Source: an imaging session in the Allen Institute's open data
# Motor cortex neurons fade from the start of a drink while the tongue keeps its pace

This session was meant to teach a mouse to fire one neuron in its motor cortex for water. By the scoreboard it went almost perfectly: the water spout reached the mouth on 172 of 174 trials. But the neuron had little to do with that. Its resting glow was enough to move the spout, and its bursts grew rarer as the session went on.

What remained was a different experiment: about half an hour of nearly free water, offered until the mouse stopped taking it. A small group of neurons fired strongly each time the tongue first met the spout. Then most of them dropped out, beginning well before the mouse refused a drop. Late in the session the tongue still opened each bout at eight or nine licks a second, while the two strongest cells gave less than a third of their earlier response. Their bursts at other moments did not shrink.

## The circuit and the task

The cells lie 150 micrometres deep in primary motor cortex, in the upper part of layer 2/3. Neurons in this layer combine sensory and frontal input, excite one another, and drive the deeper cells that project to the brainstem and spinal cord. The rhythm of licking is known to be generated in the brainstem, with cortex helping to start and aim the movement. In the tongue and jaw region of motor cortex, for example, neurons encode the direction of a lick (Mayrhofer and colleagues, Neuron, 2019). Whether this field lay in that region is not known.

The mouse, a water-restricted ten-month-old male, expressed the calcium indicator GCaMP8s in excitatory neurons. The indicator was tethered to ribosomes, a design that confines the signal largely to cell bodies (Grødem and colleagues, Nature Communications, 2023). Thirty-five hand-picked cells were followed at 58 frames a second, through 104 seconds of rest and then 36 minutes of task. Twenty showed clear calcium transients. Activity is given here as percentage brightening, and a "burst" is a transient of more than 40%.

A trial could begin only once one cell, the conditioned neuron, had been dim for a fifth of a second. The spout withdrew 7 mm, and about three-quarters of a second later a tone sounded. The spout then advanced at a speed set by how far that cell shone above a threshold. If it arrived within ten seconds, a lick in the next two seconds released water. In the published version of this task, the conditioned neuron roughly doubles its activity within 40 trials, and brief bursts deliver most of the travel in the last second (Daie and colleagues, bioRxiv preprint, 2026).

Below, "early" means 56 trials from about minute 4 to minute 15, after a fast opening block. "Middle" means the next 50 trials, and "late" means the last 30 rewarded trials, from minute 25 to minute 33. All measurements come from this one session in one mouse, whose earlier training is not recorded.

## 1. The conditioned neuron was paid for its resting glow

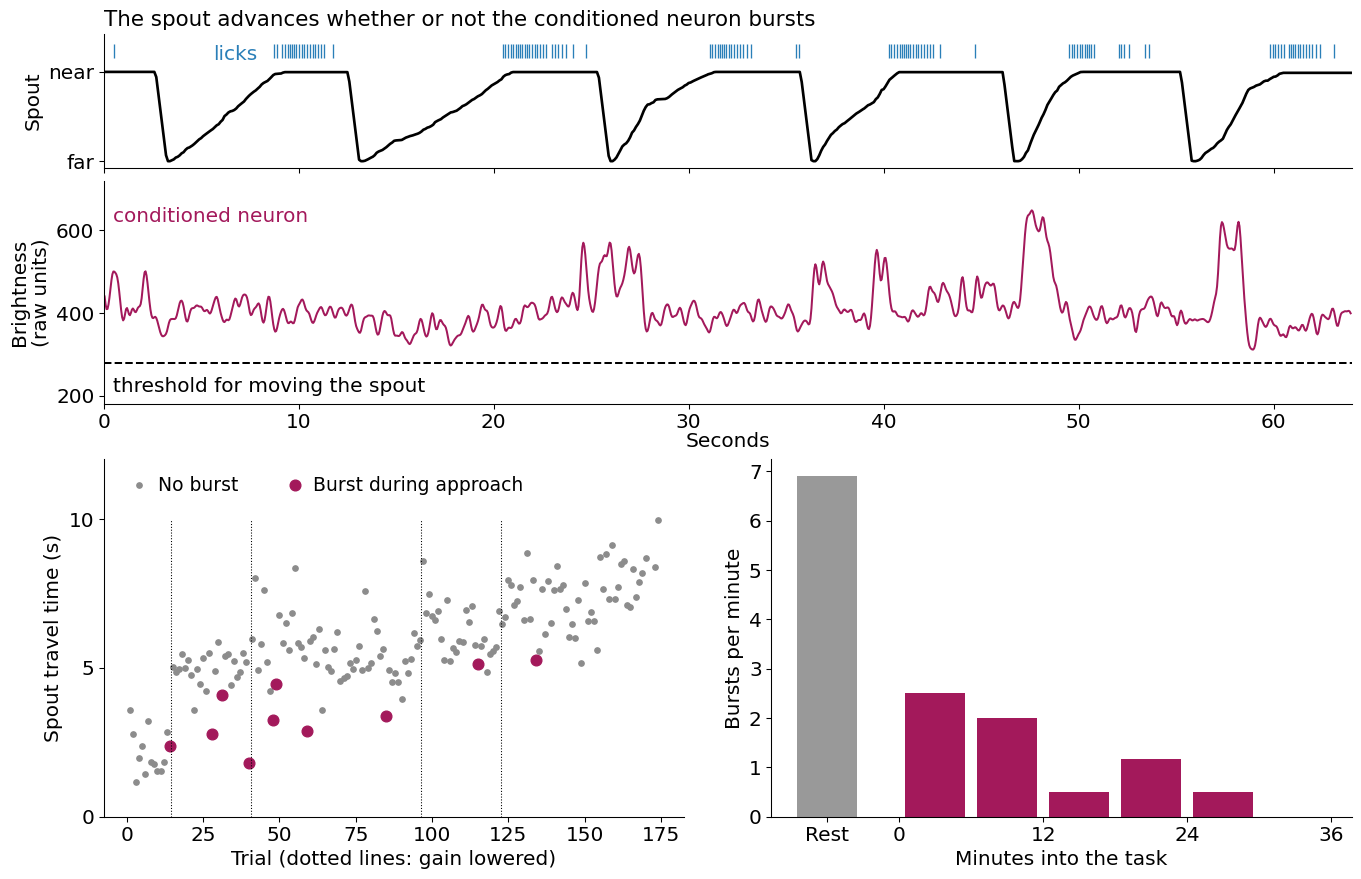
The threshold sat about 30% below the conditioned neuron's typical brightness, so the cell exceeded it in 93% of frames. The spout crept forward steadily, as the upper traces show for an unusually active minute. The last second held only 15% of its travel. The cell's brightness predicts the travel times closely (correlation 0.96), and the same prediction with the bursts erased yields just as many arrivals. About 97% of the drive to the spout remains without them.

Bursts did help when they came, saving one to two seconds. But they came during only 10 of the 174 approaches, no more often than chance timing would give. The gain was lowered four times, nearly fivefold in all, and the cell did not compensate. Median travel time simply lengthened from 1.9 to 7.6 seconds. The burst rate fell from 2.5 a minute in the first six minutes to none in the last six. Nine other cells also lost over four-fifths of their bursts, through changing state or drifting tissue.

The likely reason the cell did not learn is that reward carried almost no information about it. Reinforcement can strengthen a firing pattern only if outcomes are better with the pattern than without it. Here the same water followed bursts and silence alike. This neuron's failure to learn therefore says little about whether it could have learned.

## 2. A few cells mark the start of a drinking bout

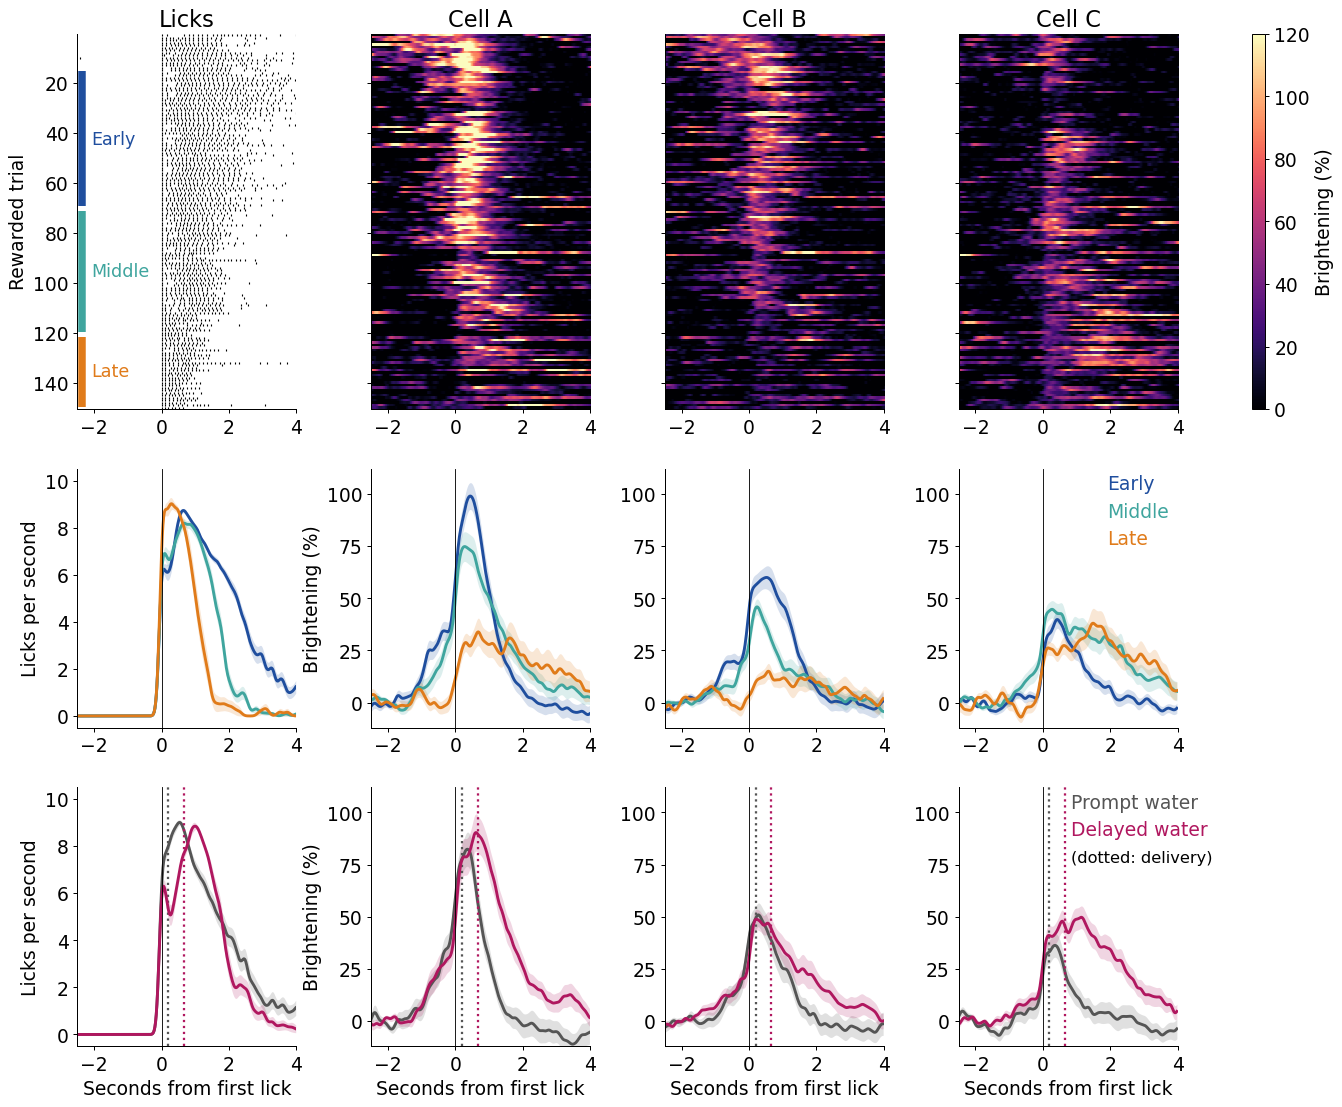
In early trials, 10 of the 35 cells brightened reliably by at least 5% around the first lick. Three dominated, called A, B and C here. Over the first second of licking they brightened by 84%, 57% and 32%, and a fourth, D, by 24%. Cell A exceeded 20% on 96% of early trials. The conditioned neuron took no part: none of its 40 bursts fell in the first second and a half of drinking, where chance would have put about four.

The three leading cells rose most steeply within about 50 milliseconds of the tongue's first contact and peaked 0.4 to 0.5 seconds later. Water did not trigger them. The mouse usually touched the spout just before it finished its travel, and on 38 early and middle trials the water came more than half a second after that touch. The cells rose just as far without it, and its delivery added no reliable step. One other cell did step up at delivery, by about 16%, but the tissue seemed to move at the same instant, so that signal is uncertain.

The response did last longer when the water was delayed (bottom row). About a second after contact, A stood at 67% on those trials, against 20% on 40 trials with water inside 0.3 seconds. C stood at 48% against 9%, while B differed less. Delayed water also meant a longer reach, so either the drop or the end of reaching could stop the response.

The three cells were not counting licks. In long early bouts the tongue was still making almost six licks a second just over two seconds after first contact, when all three were back within 4% of baseline. Brief returns to the spout between rewards raised them by only 6 to 10%.

Near the end of the session, at least, the spout's arrival alone did nothing. On 21 trials it came to the mouth and the mouse did not lick, and none of the three cells brightened. On 20 rewarded trials from the same final stretch, A and C brightened by 20 to 25%; B had faded too far to tell.

These cells thus belong to the opening of a bout, when the tongue has to find a target. A plausible division of labour is that cortex helps launch and aim the first licks and the brainstem carries on once water flows. Touch from the tongue may add to the response. These signals cannot separate a command from its immediate sensory consequence.

## 3. The response fades while the opening licks keep their pace

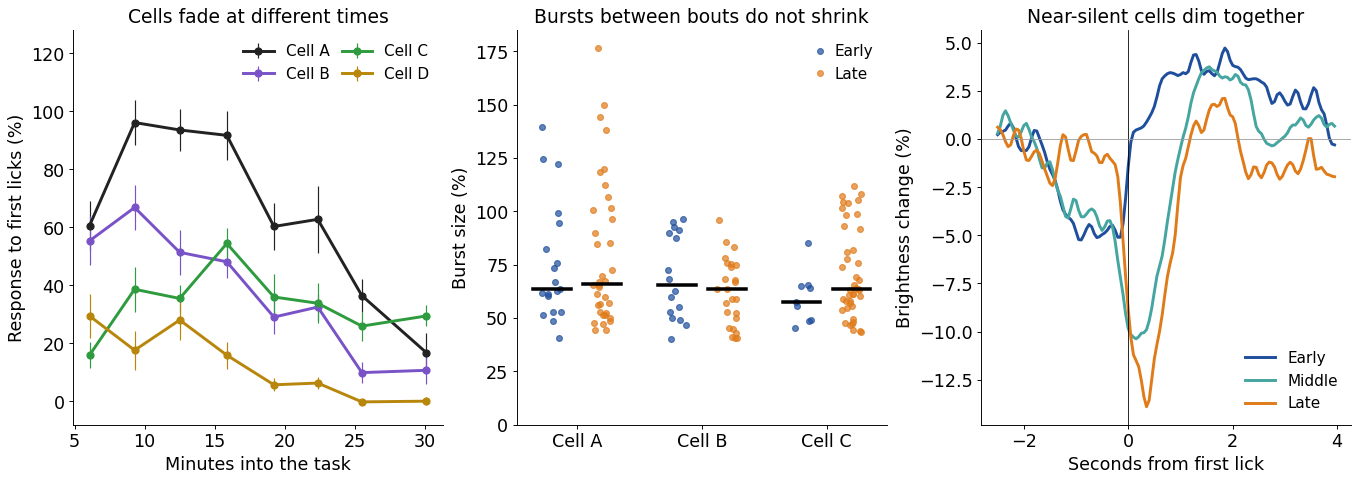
From early to late trials, A's response fell from 84% to 25%, B's from 57% to 10%, and D's from 24% to nothing. The number of responsive cells fell from ten to two. Equally small sets of early trials still reveal eight to twelve.

The cells did not fade in step (left panel). D was at half strength by about minute 18, B by about minute 20 and A by about minute 25, each estimate uncertain by several minutes. The mouse collected all of its first 130 rewards and let one go for the first time in minute 27. It took its last at about minute 33.

Licking changed too. The first second of a bout held 8.2 licks early and 8.7 late. What shrank was the bout, from about 20 licks over 2.7 seconds to 10 licks over one second. So the cells lost their response during the very part of the bout whose pace was preserved.

A cell that bleaches or drifts out of focus would also seem to fade, and the tissue did drift about 16 micrometres sideways. But A and B also burst between bouts, and those smaller bursts held up (middle panel). A's median burst was 63% early and 66% late, at about six a minute in both periods. B's was 66% and 64%, at four to five a minute. D almost never fired between bouts, and several weaker responders lost nearly all their bursts, so their disappearance lacks this safeguard.

The most natural cause is satiety. Other work has shown that thirst gates task-related activity across much of the mouse brain (Allen and colleagues, Science, 2019). A slowly falling excitatory drive would silence weakly driven cells first, which fits the order of D, B and A. It does not explain why C persisted, or why D gave only 7% in the opening block, when the mouse was thirstiest.

That reading has a serious rival: the same number of licks need not be the same movement. Early on, the tongue first met the spout 0.44 mm short of its final position, and late only 0.26 mm short. Longer reaches went with larger responses in A and B even at a given point in the session (correlation 0.28). But at similar reach distances the fade persisted, from 86% to 40% in A and from 57% to 10% in B. Allowing for reach, lick count and the wait for the slowing spout barely weakens the response's correlation with time, from −0.56 to about −0.5. It shrinks to between −0.1 and −0.2 only when the dimming of quiet cells, a probable sign of tissue movement (finding 6), is included too. Some unmeasured change in how the mouse moved may therefore lie behind the fade. Habituation and fatigue cannot be excluded either.

## 4. Activity ahead of the lick disappears altogether

Early in the session the circuit was active well before the tongue touched anything. In the second before contact, A brightened by 28%, B by 17% and D by 14%. A fifth cell, E, brightened by 12%; it peaked about 0.6 seconds before contact and had subsided by the time the others peaked. C waited for the contact itself. In late trials no cell showed a reliable rise in this period, and these four were all within 3% of baseline.

Much the same cells responded when the spout was pulled away before a trial. In early trials A, B, C and E brightened by 10 to 18%. No cell showed this reliably in the middle trials, but by then the mouse had typically stopped licking 2.7 seconds before the withdrawal, against 0.7 seconds early on. The tone, which formally opened each trial, added no reliable increase of more than 4% in any cell at any stage.

It would be tempting to call the early rise a plan or an expectation. But the tissue showed signs of movement over the same second, and those signs also vanished late (finding 6). The lick sensor registers only contact, so licks that fall short are invisible. The simpler guess is that a thirsty mouse reaches for a spout that is nearly in range, whether coming or going, and that these cells accompany the reaching.

## 5. Two cells go against the decline

The circuit did not just turn down as a whole. Cell C kept its response to the first licks, at 32% early, 40% in the middle and 27% late. It also gained a new period of activity, seen on about half of late trials. Between half a second and two seconds after the last lick of a bout, it was at baseline in early trials and averaged 26% above baseline in late ones. A showed a weaker version of this, going from 3% to 15%. C's bursts between bouts rose from 2.7 to 7.2 a minute.

C's resting brightness also rose by 28%, so better focus may have flattered its late responses. Focus cannot readily explain a change in when it fires, however. One guess is that C accompanies mouth or face movements that follow a drink once the mouse has had enough.

Another cell appeared to change its preferred event. Its small lick response of 9% vanished, while its response to the spout's withdrawal grew from 1% to 7%, and reached 12% on trials the mouse went on to ignore. One modest effect among 35 cells is only a lead.

The pattern of lick responses across cells, dominated by A, B and C, correlated at 0.99 between alternate early trials but 0.81 between early and late ones.

## 6. Most apparent suppression is probably moving tissue

During late licking, 25 of the 35 cells dimmed reliably, by 2 to 14%. At face value this looks like a wave of inhibition that strengthens with satiety.

Several things argue against that. Cells that hardly ever fired, and so had little activity to lose, dimmed at least as much as active ones. Six of the most affected dimmed together by 10% over the first second of late bouts and recovered as the bout ended (right panel of the previous figure). At the same moments the image shifted by one to two micrometres and matched its reference picture about 10% less well. Beyond the fluctuation shared with the quiet cells, no cell dimmed by more than about 7%. The likeliest cause is that some movement displaces the brain slightly, carrying cell bodies out of focus. Licking as such is not enough, since early bouts at the same pace brought no dimming. Real inhibition may be present, but this session cannot establish it for any cell.

The dimming may serve as a rough witness of movement. In early trials it began more than a second before contact, reached 5% and lifted at contact. In late trials it was absent until contact. It is also far too small to produce the fading of A and B, which lost 70 to 80% of their responses.

## 7. The lick cells fire together at rest, where the conditioned neuron briefly joins them

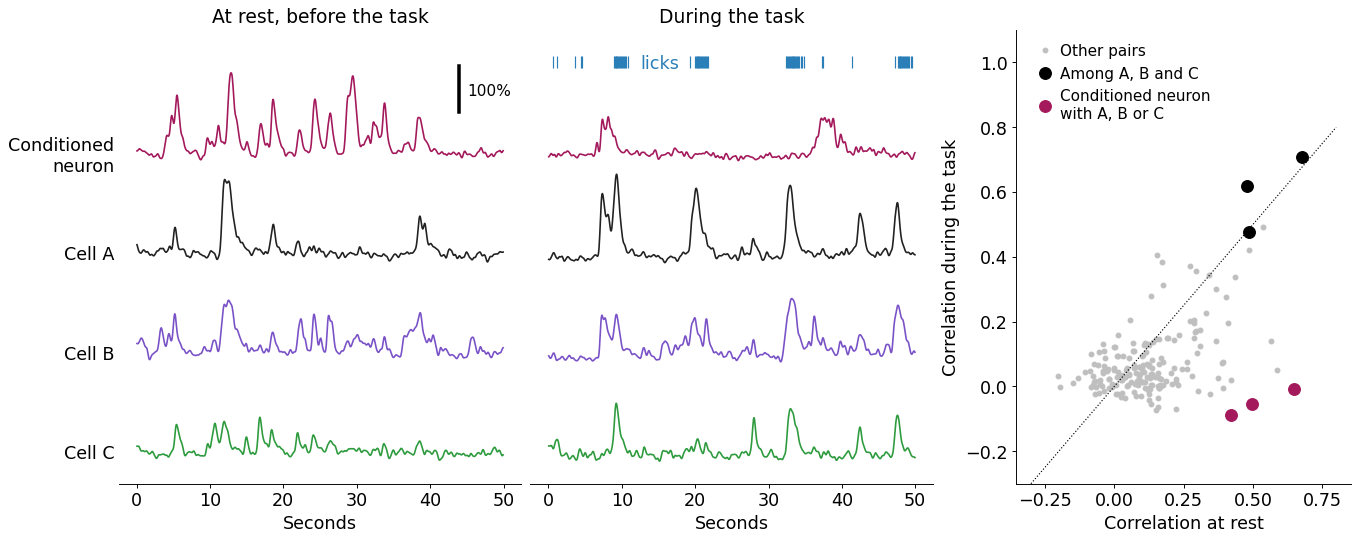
Cells A, B and C were already a group before the first trial. Their pairwise correlations were 0.48 to 0.68 at rest, against 0.11 for a typical pair of active cells. In the task they were 0.48 to 0.71, and still 0.41 to 0.55 away from any recorded lick. Their frame-to-frame noise was independent, so they are not one cell counted three times. More broadly, pairs that were correlated at rest tended to be correlated in the task (0.47 across 190 pairs, well beyond chance). Shared input or mutual excitation could hold such a group together. So could a movement that the mouse makes both at rest and while drinking.

The surprise is the conditioned neuron. At rest it fired 12 bursts, typically twice the size of its later ones, and its correlation with the group was 0.62. It joined all seven of the group's resting bursts, though so busy a cell would have met about five by chance. In the task it joined 4 of 239; the middle panel includes one of these rare occasions. Its correlation with the group fell to −0.06, and no stretch of the task as long as the rest period exceeded 0.18. The separation was there in the first few minutes, so it does not look like gradual learning.

The resting evidence is thin, because all 12 bursts, and all seven of the group's, came in a single episode of about 35 seconds, during which behaviour was not measured. The cell may also have been chosen because of that episode, which would exaggerate its later decline. Some other pairs lost their resting correlation as well. One guess is that the episode was a behaviour such as grooming, which recruits both the lick cells and the conditioned neuron, whereas drinking recruits only the former. Either way, firing together at rest was no guarantee of firing together in the task.

## What this circuit appears to do

In this patch of layer 2/3, a small group of excitatory neurons fires together as the tongue reaches for and first touches a target. Its activity starts before the water and subsides once drinking is under way, while the rhythm of licking carries on. It is strongest while the mouse is eager, and most of it is gone while the mouse is still drinking at full speed in shorter bouts. Whether the cells help to produce that eagerness or only reflect the movements that express it remains open. Following the tongue on film, and restoring thirst late in a session, would help to tell the two apart.

